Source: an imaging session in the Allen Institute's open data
# A 4.6 Hz rhythm keeps interrupting the inhibitory cells of a resting mouse's visual cortex

This mouse watched films for 76 minutes and never ran. Its visual cortex was far from steady. About seven times a minute, the inhibitory network broke into a rhythm of four or five beats per second. Most inhibitory neurons lost activity, a small group that otherwise followed the film closely fell hardest, and for about a second the population's account of the screen became blurred.

These interruptions were not random. Some moments in the film invited them. With a twitch of the body, enough to turn the running disc by little more than a millimetre, they stopped, only to become more likely two seconds later. What a record of running speed would call a single state, "stationary", held several very different conditions of cortical inhibition.

## The circuit and the experiment

Inhibitory neurons in the cortex come in a few families. From other work, parvalbumin cells inhibit the cell bodies of excitatory neurons and track the overall level of local activity. Somatostatin cells inhibit dendrites and pool excitation from a wide surrounding area. VIP cells mainly inhibit other inhibitory cells, especially somatostatin cells. Layer 1, at the surface, has its own inhibitory cells, placed among fibres arriving from distant parts of the brain. Arousal affects these types differently (Bugeon and colleagues, 2022).

Here all the families carried the calcium indicator jGCaMP8s, so they were seen together but could not be told apart by their label. The recording covers 581 inhibitory cell bodies in the primary visual cortex of a female mouse nearly five months old. They lay in eight planes, 40 to 320 µm deep, in a column 400 µm wide, running from layer 1 to about the bottom of layer 2/3. The mesh of inhibitory axons and dendrites between them, the neuropil, was also visible, and its light mixes with theirs. Each plane was imaged 9.5 times a second. Because pairs of planes were visited in turn, activity shared across depths could be followed 38 times a second.

There was no task and no reward. The mouse saw 55 clips once each and, in the middle of the session, one 81-second film 20 times in a row. It never moved the disc faster than 3 cm/s, but it made brief twitches and longer spells of back-and-forth fidgeting. No pupil or eye record was available.

Changes in activity are given in units of each cell's own standard deviation (SD). All measurements come from this one session. Published results and guesses are marked as such.

## The inhibitory network beats in one-second bursts

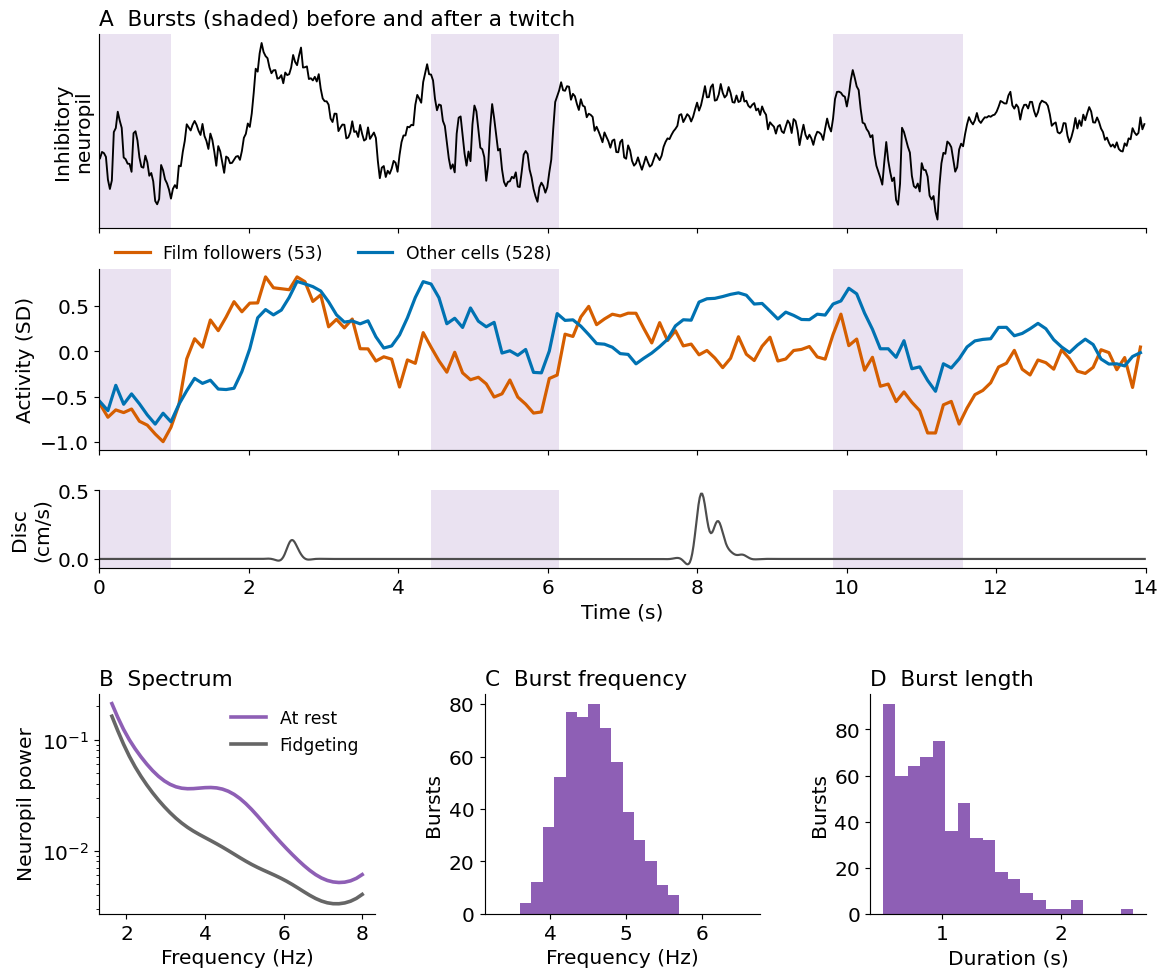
The inhibitory neuropil produced 567 bursts of rhythm, each at least half a second long and reaching three times the usual amplitude for that frequency range. Panel A shows three clear ones. The median frequency was 4.6 Hz, and nine in ten bursts lay between 4.0 and 5.3 Hz. The median burst lasted 0.9 seconds, about four beats, and the longest lasted 2.6 seconds. Together they filled 12% of the session. A somewhat stricter or looser definition puts that share between 9% and 13%.

The whole column beat together. During bursts the neuropil rhythm in the upper four planes matched that in the lower four with a correlation of 0.97, and all depths peaked within about 11 milliseconds of one another. Cell bodies took part: 84% of them oscillated more strongly than the neuropil around them.

Shaking of the brain is an unlikely cause. Displacement should brighten some cells and dim others, yet all 581 brightened in the same half of the cycle, and 83% still did with the neuropil signal removed in full. The bursts also avoided movement. They occupied 14% of the time when the mouse was still and under 1% of the time when it fidgeted. Light leaking from the screen cannot explain them in general, because the same scene brought a burst on one showing and none on the next.

Electrical recordings have described a 3–5 Hz rhythm in mouse visual cortex that reduces visual responses (Einstein and colleagues, 2017). It has been tied to the loop between thalamus and cortex and likened to the human alpha rhythm (Nestvogel and McCormick, 2022), although its origin is still debated. The bursts here are probably the same phenomenon, seen from the side of the inhibitory cells.

## Most inhibitory cells lose activity in a burst, and a few gain it

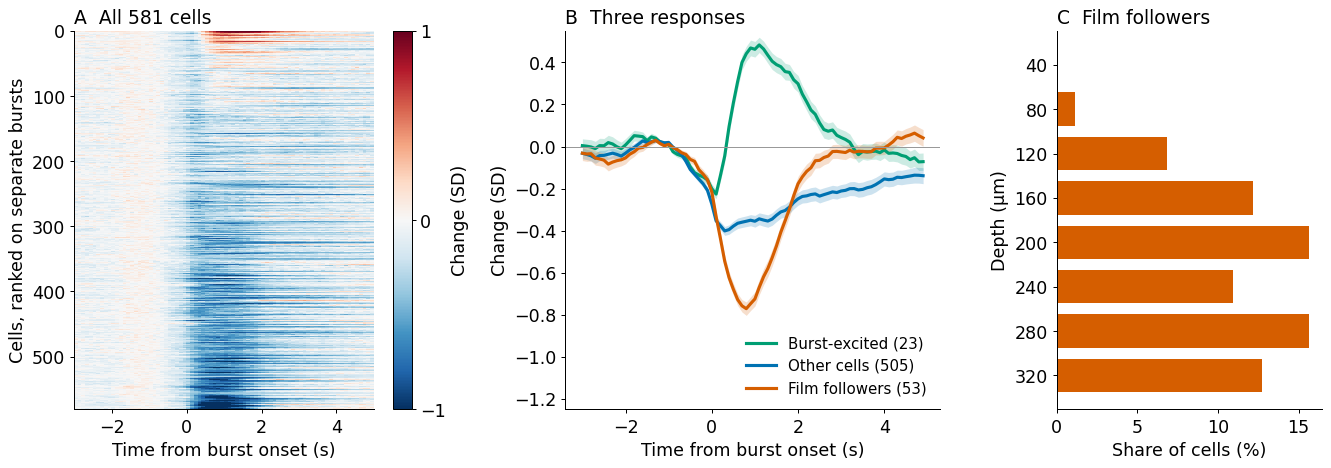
One might expect a rhythm that suppresses vision to come with more inhibitory activity. Averaged over its beats, it came with less. Activity fell significantly in 87% of cells, with a median change across all cells of 0.31 SD, or 6% of baseline fluorescence. The share that fell was similar at every depth, from 84% to 92%. In most cells the dip was longer than the burst: it began about half a second before the rhythm was detected and took several seconds to fade (panel B).

A lull in the film was not the explanation. Compared with the same scene on showings without a burst, as in panels A and B, 83% of cells still fell. With the neuropil removed in full, 73% did. The size and sign of the change were a consistent trait of each cell, agreeing between alternate bursts with a correlation of 0.99.

Thirty-five cells, 6% of the total, went the other way after sharing in the early sag. They occurred at all eight depths, but nearly half lay at 40–80 µm. Of 23 cells that rose clearly during bursts in the once-only clips, 21 rose again during bursts in the repeated film. These cells also beat unusually strongly, at 1.8 times the amplitude of their surroundings.

A plausible mechanism is a withdrawal of steady excitation, which is replaced by brief volleys with near-silence between them. Most cells would lose more in the gaps than they gain from the volleys. A few cells that respond strongly to synchronous input would come out ahead. Bugeon and colleagues found several types especially active in oscillating states, including probable parvalbumin basket cells and one kind of neurogliaform cell. Layer 1 has almost no parvalbumin cells, so my guess is that this minority is a mixture.

## A deeper group follows the film and falls hardest in bursts

Most of the population varied along a continuum and did not divide cleanly into types. One group stood apart: 53 cells, 9% of the total, whose activity rose and fell together during the once-only clips. The repeated film, taken alone, grouped 44 of them together again. I call them film followers.

They were almost absent near the surface (panel C above). They made up 1 of the 159 cells at 40–80 µm, and 47 of the 349 cells at 160 µm and below. Their responses repeated more faithfully from one showing to another, with a median correlation of 0.37, against 0.24 for the other cells and 0.25 for other cells at similar depths. They had no monopoly on vision, however. Only 17 of the 58 most reliable cells belonged to the group.

Bursts hit them about twice as hard as the rest. Relative to the same scene without a burst, they fell by 0.76 SD, against 0.32 SD. The group fell in 97% of the bursts that allowed this comparison. Their cell bodies also showed no more of the beat than the neuropil around them, whereas other cells showed about 20% more. They tracked the network's fast fluctuations just as poorly between bursts, so this is a standing trait, either of their firing or of a sluggish calcium signal.

My guess is that many are somatostatin cells. That family is scarce in layer 1, and its excitatory synapses strengthen during sustained firing, so short volleys separated by pauses should drive it poorly. If so, each burst briefly lifts inhibition from the dendrites of excitatory neurons. One observation sits uneasily with this. Somatostatin cells are known to increase their activity when a mouse runs during visual stimulation (Pakan and colleagues, 2016), and these cells gained little when this mouse fidgeted. Fidgeting may simply be a weaker or different state.

## The code for the film is stable, but bursts blur it

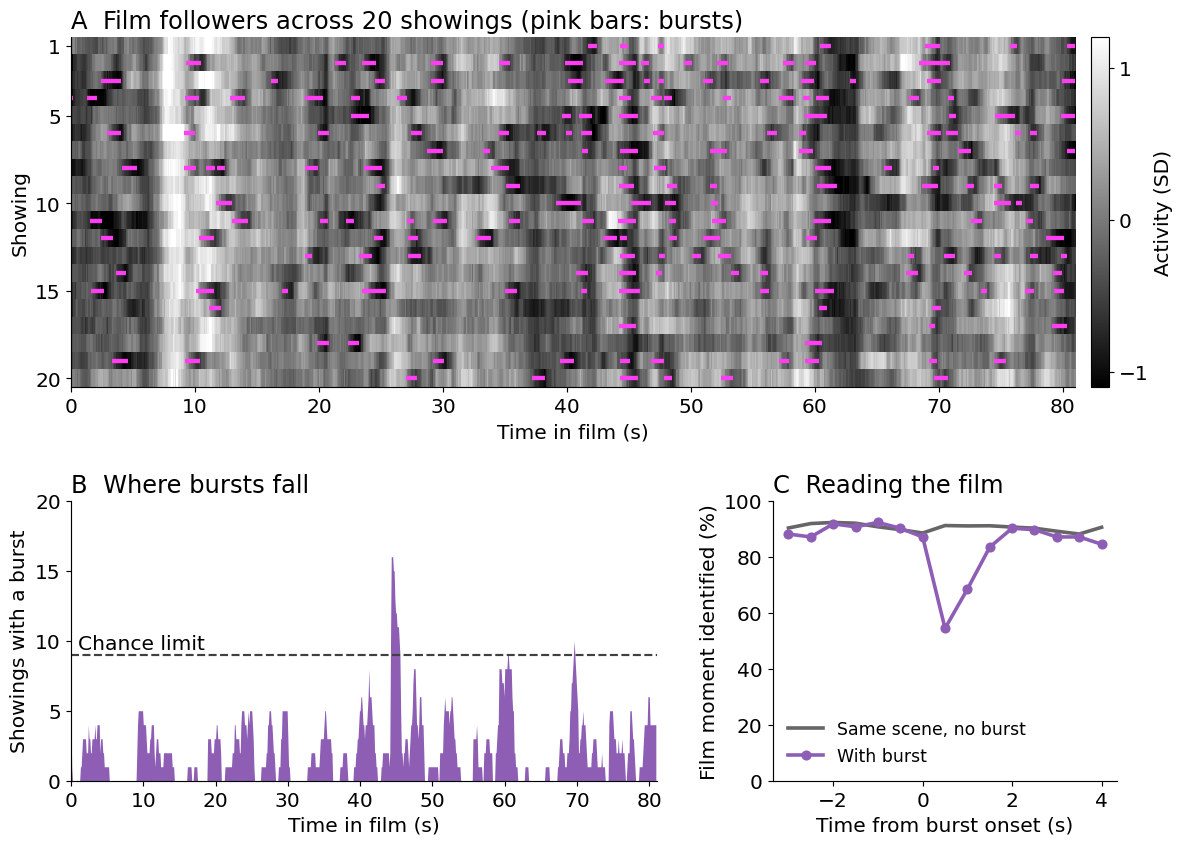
Nearly every cell carried something about the film: 577 of 581 repeated their responses better than chance. A typical cell was noisy, with a correlation of 0.25 between single showings, but together the cells were precise. Their joint activity on one showing, compared with the other 19, identified the correct half-second of the film 85% of the time. Guessing would succeed 0.6% of the time.

Preferences held steady over the 27 minutes of repetition. A cell's average response in the first ten showings matched that in the last ten with a median correlation of 0.78. Odd and even showings, which leave no room for drift, gave 0.76. Showings 15 apart were as alike as neighbouring ones.

The conspicuous failures lasted about a second. In panel A, the film followers draw vertical stripes where they respond to the same scene each time. Dark holes interrupt the stripes, typically at or just after a burst. During bursts, the whole population identified the correct half-second 55% of the time, against 91% for the same scenes without a burst. The loss appeared in 18 of the 20 showings, and accuracy recovered within two seconds of burst onset (panel C).

Allowing for each cell's average rise or fall in bursts did not restore accuracy, so the cells had lost some of their scene-specific pattern. Most errors were near misses, with 86% of answers in bursts within one half-second step, against 98% otherwise. Much of that remainder appears to be calcium lingering from just before the burst. With its slow decay taken out, only about 30–60% of answers came that close, depending on the method, against 90% or more otherwise.

Fidgeting changed the cells' activity more than bursts did, yet left the film almost as readable, at 88% against 92%. This required discounting fluctuations that the cells share; a plain match to the usual pattern fell from 69% to 46%. Movement probably adds a shared drive while visual input continues to arrive, whereas the rhythm imposes its own timing on that input.

## The film influences when bursts come, but repetition does not multiply them

Bursts favoured certain scenes (panel B above). At about 44 seconds into the film, a burst appeared on 16 of the 20 showings, where chance would rarely give more than nine at any point. Conversely, 28% of the film never coincided with a burst, compared with 9% expected.

At that hot spot even the individual beats lined up across showings, so it could reflect flicker or rhythmic motion in the scene; the film images were not available. Without that scene, burst timing still correlated between showings at 0.08, where chance stayed below about 0.02. That is a real but weak influence. The film seems to shift the odds, perhaps through sudden changes in visual drive, while the state of the brain decides whether a burst follows.

In other work, several days of exposure to a stimulus make it more likely to evoke a 5 Hz rhythm (Kissinger and colleagues, 2018; Gao and colleagues, 2021). Twenty showings did nothing comparable to the overall rate here. Bursts came 7.2 times a minute in the opening clips, 7.1 in the repeated film and 8.1 in the closing clips. Away from fidgeting, the rate was 8.6 a minute in the first ten showings and 8.1 in the last ten. The mouse's earlier exposure to the films is unknown. Any strengthening by familiarity may need more exposure, or sleep.

## With a twitch, most cells are excited and the rhythm pauses, then rebounds

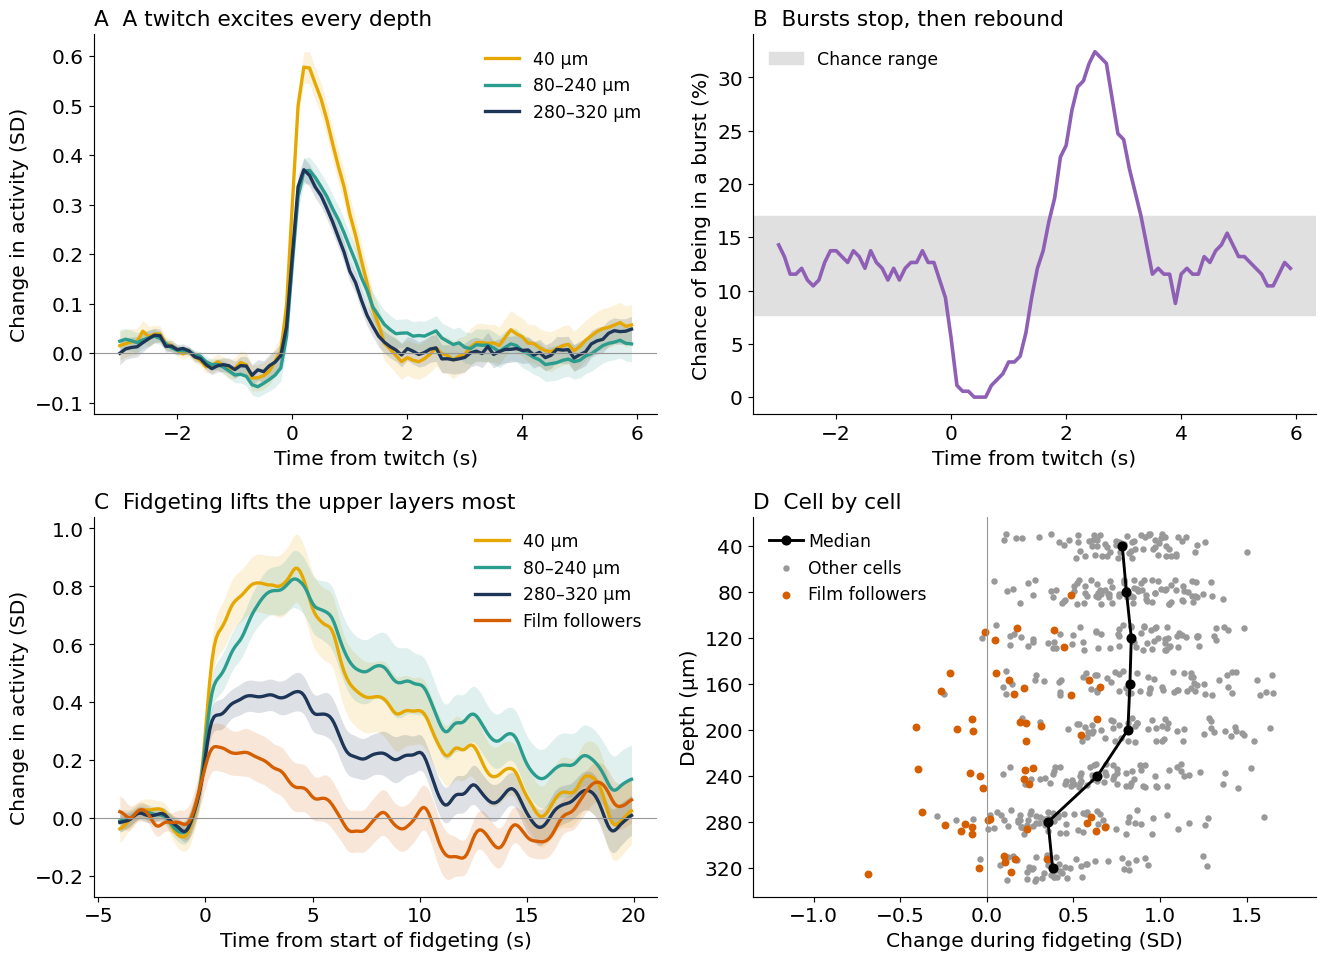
The mouse made 182 isolated twitches, each shorter than a second, with a median disc travel of 1.4 mm. These tiny movements were accompanied by significant rises in 92% of the inhibitory cells and falls in only three cells. With the neuropil removed in full, 72% still rose. Activity peaked about 0.2 seconds after the twitch began and had halved by about one second (panel A).

Every depth responded. The median rise looks larger at 40 µm, 0.47 SD against 0.30 SD below, but less neuropil was subtracted there. Removing it in full at every depth narrows the gap to 0.24 against 0.19 SD, so a special role for layer 1 is doubtful. The rise largely remained when the expected response to the film was taken away. Its uniform sign, and its persistence after the disc stopped, argue against tissue displacement.

The rhythm then went through a clear sequence (panel B). Before a twitch, the network was in a burst 13% of the time. In the following second this fell to 1%. At 2.5 seconds it overshot to 32%. A new burst began 1.5 to 3 seconds after 35% of twitches, against 18% of arbitrary moments. The film did not create this link: during the repeated film the figures were 40% after a twitch and 20% at the same scenes on other showings.

A plausible mechanism is a short pulse of arousal. It would excite inhibitory cells and depolarise thalamic neurons out of their bursting mode. As the pulse faded, the thalamus would pass back through the range in which it oscillates most easily.

Twitches changed the timing of bursts more than their number. The four seconds after a twitch held 0.55 bursts on average, against 0.50 after arbitrary moments. Just 19% of bursts began one to three seconds after a movement started, where chance would give 15%. Population surges without disc movement were also followed by extra bursts, in 29% of cases, although the surge at the start of each clip was not, at 15%. Part of the twitch response could also be visual, if the eyes moved with the body. Consistent with that, cells that responded strongly to twitches tended to respond strongly to the start of clips, with a correlation of 0.46.

## Sustained fidgeting separates the upper cells from the deeper ones

Longer movements produced a clear pattern across depth. In 41 spells of fidgeting, with a median length of six seconds, 90% of cells rose and only six cells fell. Fluorescence in the upper cells kept building for about four seconds, while the deepest cells levelled off almost at once (panel C).

The median rise was 0.81 SD at 40–200 µm, 0.64 SD at 240 µm and 0.35 SD at 280–320 µm (panel D). The upper cells outdid the deepest ones in 35 of the 41 spells. Deep images are noisier, but cells with similar noise still differed, at 0.81 against 0.41 SD. The gap also survived full removal of the neuropil. In plain fluorescence the contrast was smaller, 15% against 10%. Individual cells kept their character, with responses agreeing between alternate spells at a correlation of 0.80.

Film followers were the main exception. Most of them, 41 of 53, responded to a twitch, but during sustained fidgeting they rose by only 0.14 SD, against 0.75 SD for the rest. The gap was much the same in the repeated film, which had played no part in defining the group.

Sustained movement therefore favours the upper 200 µm, where VIP and layer 1 cells are known to be common and to respond to acetylcholine. Inhibition from VIP cells could cancel its effect in the film followers, although that wiring is an inference from other work. The slow climb need not mean a slow input. Firing inferred from the fluorescence jumped at the start of a spell and rose no further, so calcium accumulating in the cell bodies may explain it.

## What this session leaves open

This is one column in one unusually still mouse, and the 12% of time spent in bursts may be particular to it. A seated mouse also moves its face and eyes in ways the disc cannot register, so "arousal" here is an interpretation. Excitatory cells and the thalamus were not recorded. Baseline brightness changed by more than a quarter in 71% of cells over the session, probably from slow focal drift and bleaching, so nothing can be concluded about slow changes in overall firing. The burst and movement responses are comparisons across a few seconds and are much less exposed to that drift.

Within those limits, the inhibitory cells of this resting cortex held a precise and stable representation of a film, and were repeatedly pulled away from it for a second at a time. The clearest prediction concerns the 53 film followers. If their molecular identity is determined, they should prove rich in somatostatin cells.

